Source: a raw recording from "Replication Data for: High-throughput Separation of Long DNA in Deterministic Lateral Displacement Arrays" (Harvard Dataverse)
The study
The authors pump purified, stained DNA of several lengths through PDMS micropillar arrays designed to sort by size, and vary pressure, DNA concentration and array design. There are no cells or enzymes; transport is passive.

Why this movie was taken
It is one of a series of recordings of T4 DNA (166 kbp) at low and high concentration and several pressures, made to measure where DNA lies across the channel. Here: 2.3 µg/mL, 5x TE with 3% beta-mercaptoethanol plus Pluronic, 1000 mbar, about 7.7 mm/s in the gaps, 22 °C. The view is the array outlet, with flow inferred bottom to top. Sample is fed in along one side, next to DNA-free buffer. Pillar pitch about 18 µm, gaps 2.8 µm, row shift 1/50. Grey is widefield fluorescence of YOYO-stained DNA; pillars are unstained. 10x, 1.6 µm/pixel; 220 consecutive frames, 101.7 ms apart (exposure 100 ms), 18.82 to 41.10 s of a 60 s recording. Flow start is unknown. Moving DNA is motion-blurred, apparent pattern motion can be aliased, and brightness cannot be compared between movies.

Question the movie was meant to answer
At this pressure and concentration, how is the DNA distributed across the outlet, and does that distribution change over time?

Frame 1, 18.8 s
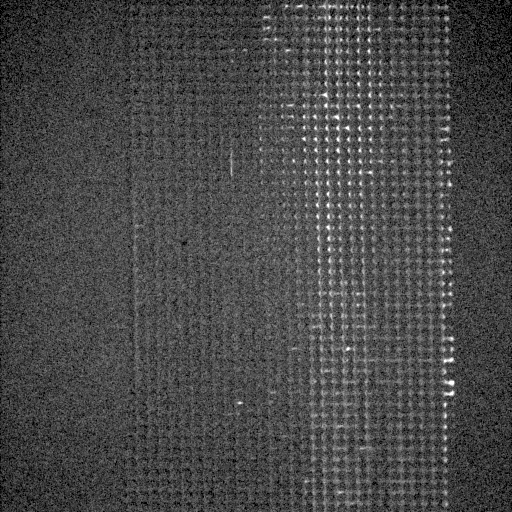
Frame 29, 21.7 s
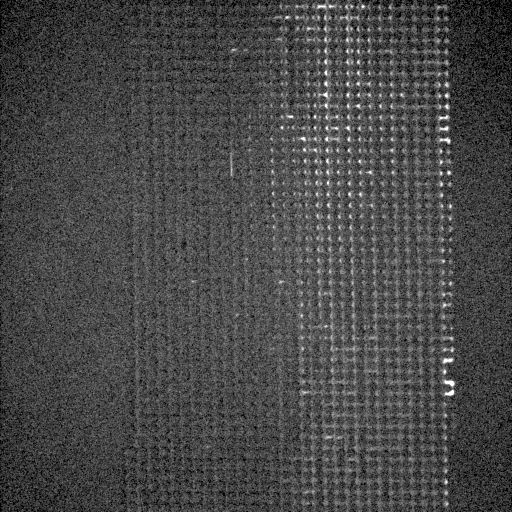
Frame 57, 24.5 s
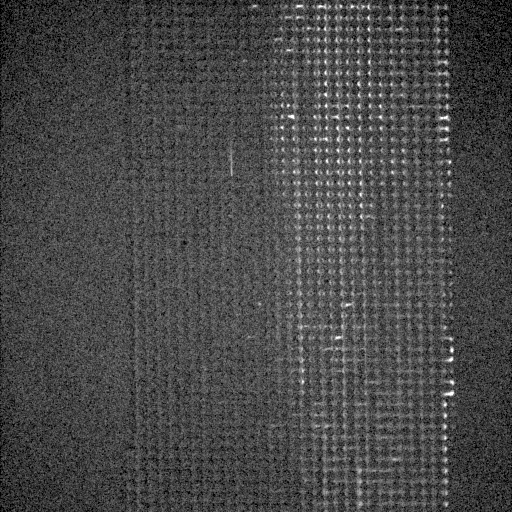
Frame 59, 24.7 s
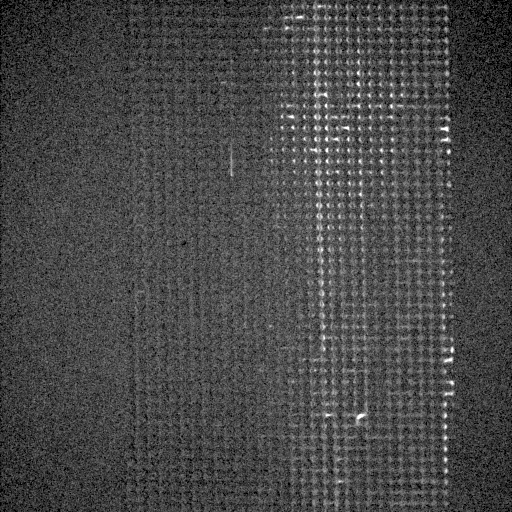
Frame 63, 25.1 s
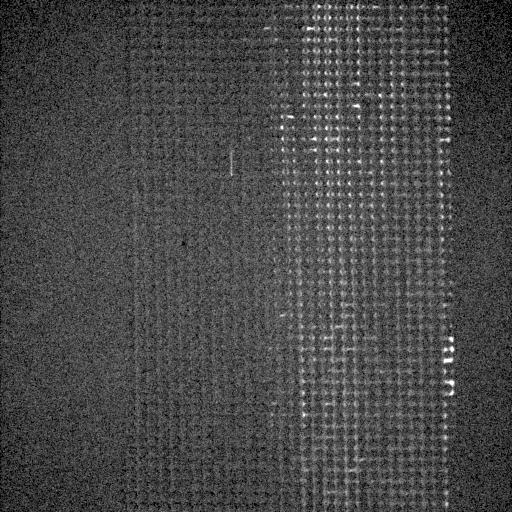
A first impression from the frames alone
DNA changes lane or slows in the same few rows at the wall and in the mid-channel band. Seen: the rows holding the bright wall sites are roughly the rows where short cross-flow patches recur in the band. This is true of both the upstream and the downstream wall group. The notes treat wall sites and band patches separately. Known: in a uniformly tilted array all rows are nominally equivalent, so crossings should not favour certain rows across the width. Inference: something row-wide may steer DNA sideways there, such as a rounded or stepped row shift in the mask, a stitching line, or flow disturbed by the wall edge and felt several columns inward. A row-wide steering error would matter for sorting, because it could produce column changes that look like undisplaced zigzag motion.

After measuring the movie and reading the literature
DNA patch zones only loosely match wall spots
Sideways DNA patches do cluster in two zones that overlap the bright wall rows, but the match is loose and not row by row: many patches in one zone are, on average, ordinary lane changes, and in the other they recur at particular single pillar gaps.

Against the reading first: bright wall rows do carry more band patches than shifted controls (8 rows, p 0.022; at 2000 mbar 11 rows, none of 45 shifts as high). The first reader saw a real coarse coincidence. Direct tests of a row-wide cause (beads, bright field, SEM) cannot be run, and my pillar-position test is too weak to exclude one extra sub-micron row shift.

The coincidence is not row by row. Wall brightness and band rate are uncorrelated over 46 rows (rho 0.01; 0.09 at 2000 mbar), 16 non-bright rows are also above the median, and inside the upstream wall group the two dim rows are as active as the five bright ones (9.3% and 10.3% against 8.3-9.6%). Activity continues upstream where the wall is plain. The pattern is best described as two active zones, one with an oblique edge, that happen to contain the wall groups.

The zones are more than camera noise: slot fluctuation is two to three times that expected at matched brightness in the active zones. But patches are the tail of ordinary DNA flicker: scaling by each slot's own flicker leaves few events and removes the downstream zone.

Upstream, averages show zigzag lane changes from left to right lane: 465 of 861 events at y 337-393 and 199 of 333 at y 404-426 have that sign, 8 of 9 rows, with intervals above zero; 2000 mbar agrees in 8 of 9 rows. One frame later only the right-hand downstream lane is bright. Rows y 293-326 show no such effect at 1000 mbar (181 of 375). A lane-correlation test disagreed at 1000 mbar and agreed at 2000 mbar. Middle rows gave the opposite sign at 1000 mbar (57 of 140).

Downstream, 14 of the 22 busiest slots are shared between 1000 and 2000 mbar (3.4 expected), with no net lane change (192 of 432). Snagging or slot defects are an untested explanation, and frame-to-frame persistence is weak.

Why the middle is quiet is open: slots look dark there, but shading reverses along the view, so focus or tilt may contribute. Row sums can make a local patch look row-wide, and all low-concentration movies show one device area.

The nearest opened paper is the source, PMC9611613, which describes blobs between rows and cross-flow stretching but no row or slot map in the text read. PMC10893274 reports DNA gathering in pillar gaps. Row-wide steering is not supported; ordinary zigzag motion plus local irregularity is the likelier reading.

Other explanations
Row-wide steering (mask rounding, stitching): about 8%, raised because the group-level excess beats shift nulls. Against: dim wall rows are equally active, oblique zone edge, single-slot differences, lane changes in one zone and none in the other. A small mask step is not excluded; beads, bright field and SEM cannot be run.
Wall disturbance felt inward: about 4%. For: the left wall resets by a column near y 447 and the last right-hand gap changes over the view. Against: x 375-428 has low rates, 0.1-0.8% over y 300-470.
Optics (focus or tilt) as main cause of the zoning: about 23%. For: pillar relief reverses along the view. Against: sparse-half events at y 249-271 where the band has none, and sharp differences between neighbouring slots.
Camera noise: rejected; slot SD is 16.6, 8.6 and 20.0 against 4.9-6.0 expected. DNA density alone: lane brightness varies 1.3-fold, rates about 20-fold.

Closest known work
PMC9611613 (opened): nearest; same data and device; blobs between rows and cross-flow stretching, no row or slot map.
PMC10893274 (opened, passages): quadratic arrays at high DNA concentration; DNA builds up and sheds in streamwise pillar gaps, polymers stick at trailing pillar edges, fabrication defects visible. Differs: concentrated DNA waves, no DLD row-shift map.
PMC10603618 (opened by keywords, no match; abstract only): DNA waves and pillar symmetry.
PMC5827740, PMC6110767 (not opened; search abstracts only): viscoelastic DLD and flow lanes.
Left as new: only the map of where patches occur and which slots recur, in one device area.

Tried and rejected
Equal-time lane cross-correlation, right minus left: against crossings in the main movie upstream zone (-0.043, -0.070 to -0.012), for them at 2000 mbar (0.064, 0.029 to 0.105); middle zone negative in both (-0.074, -0.053); top null in both. Mixed, so given no weight.
Crossing score in the middle rows: opposite sign in the main movie (57 of 140 positive, -2.47 to -0.25), null at 2000 mbar (71 of 117, -0.20 to 2.35); unexplained.
Upstream slot-by-slot map 1000 vs 2000 mbar: rho 0.27, below null maximum 0.30, so no fixed slots are claimed there.
2000 mbar zones: downstream rate fell from 3.2% to 1.3% between halves, row profile rho 0.67.
Band centroid per row: sampling beat, unused. Band pillar phase is DNA-biased, so only the sparse half was used. Slot-profile optics could not separate slot width from focus.
Projection and excerpt: the mean image cannot make single-frame events, but medians and per-row sums pool slots and can make a local patch look like a row. 100 ms blur merges motion within a frame, so patch and streak order is inferred from averages. Only 22 s of 60 s was seen; 0.5 px smoothing and gamma change thresholds, addressed by the noise-matched test.

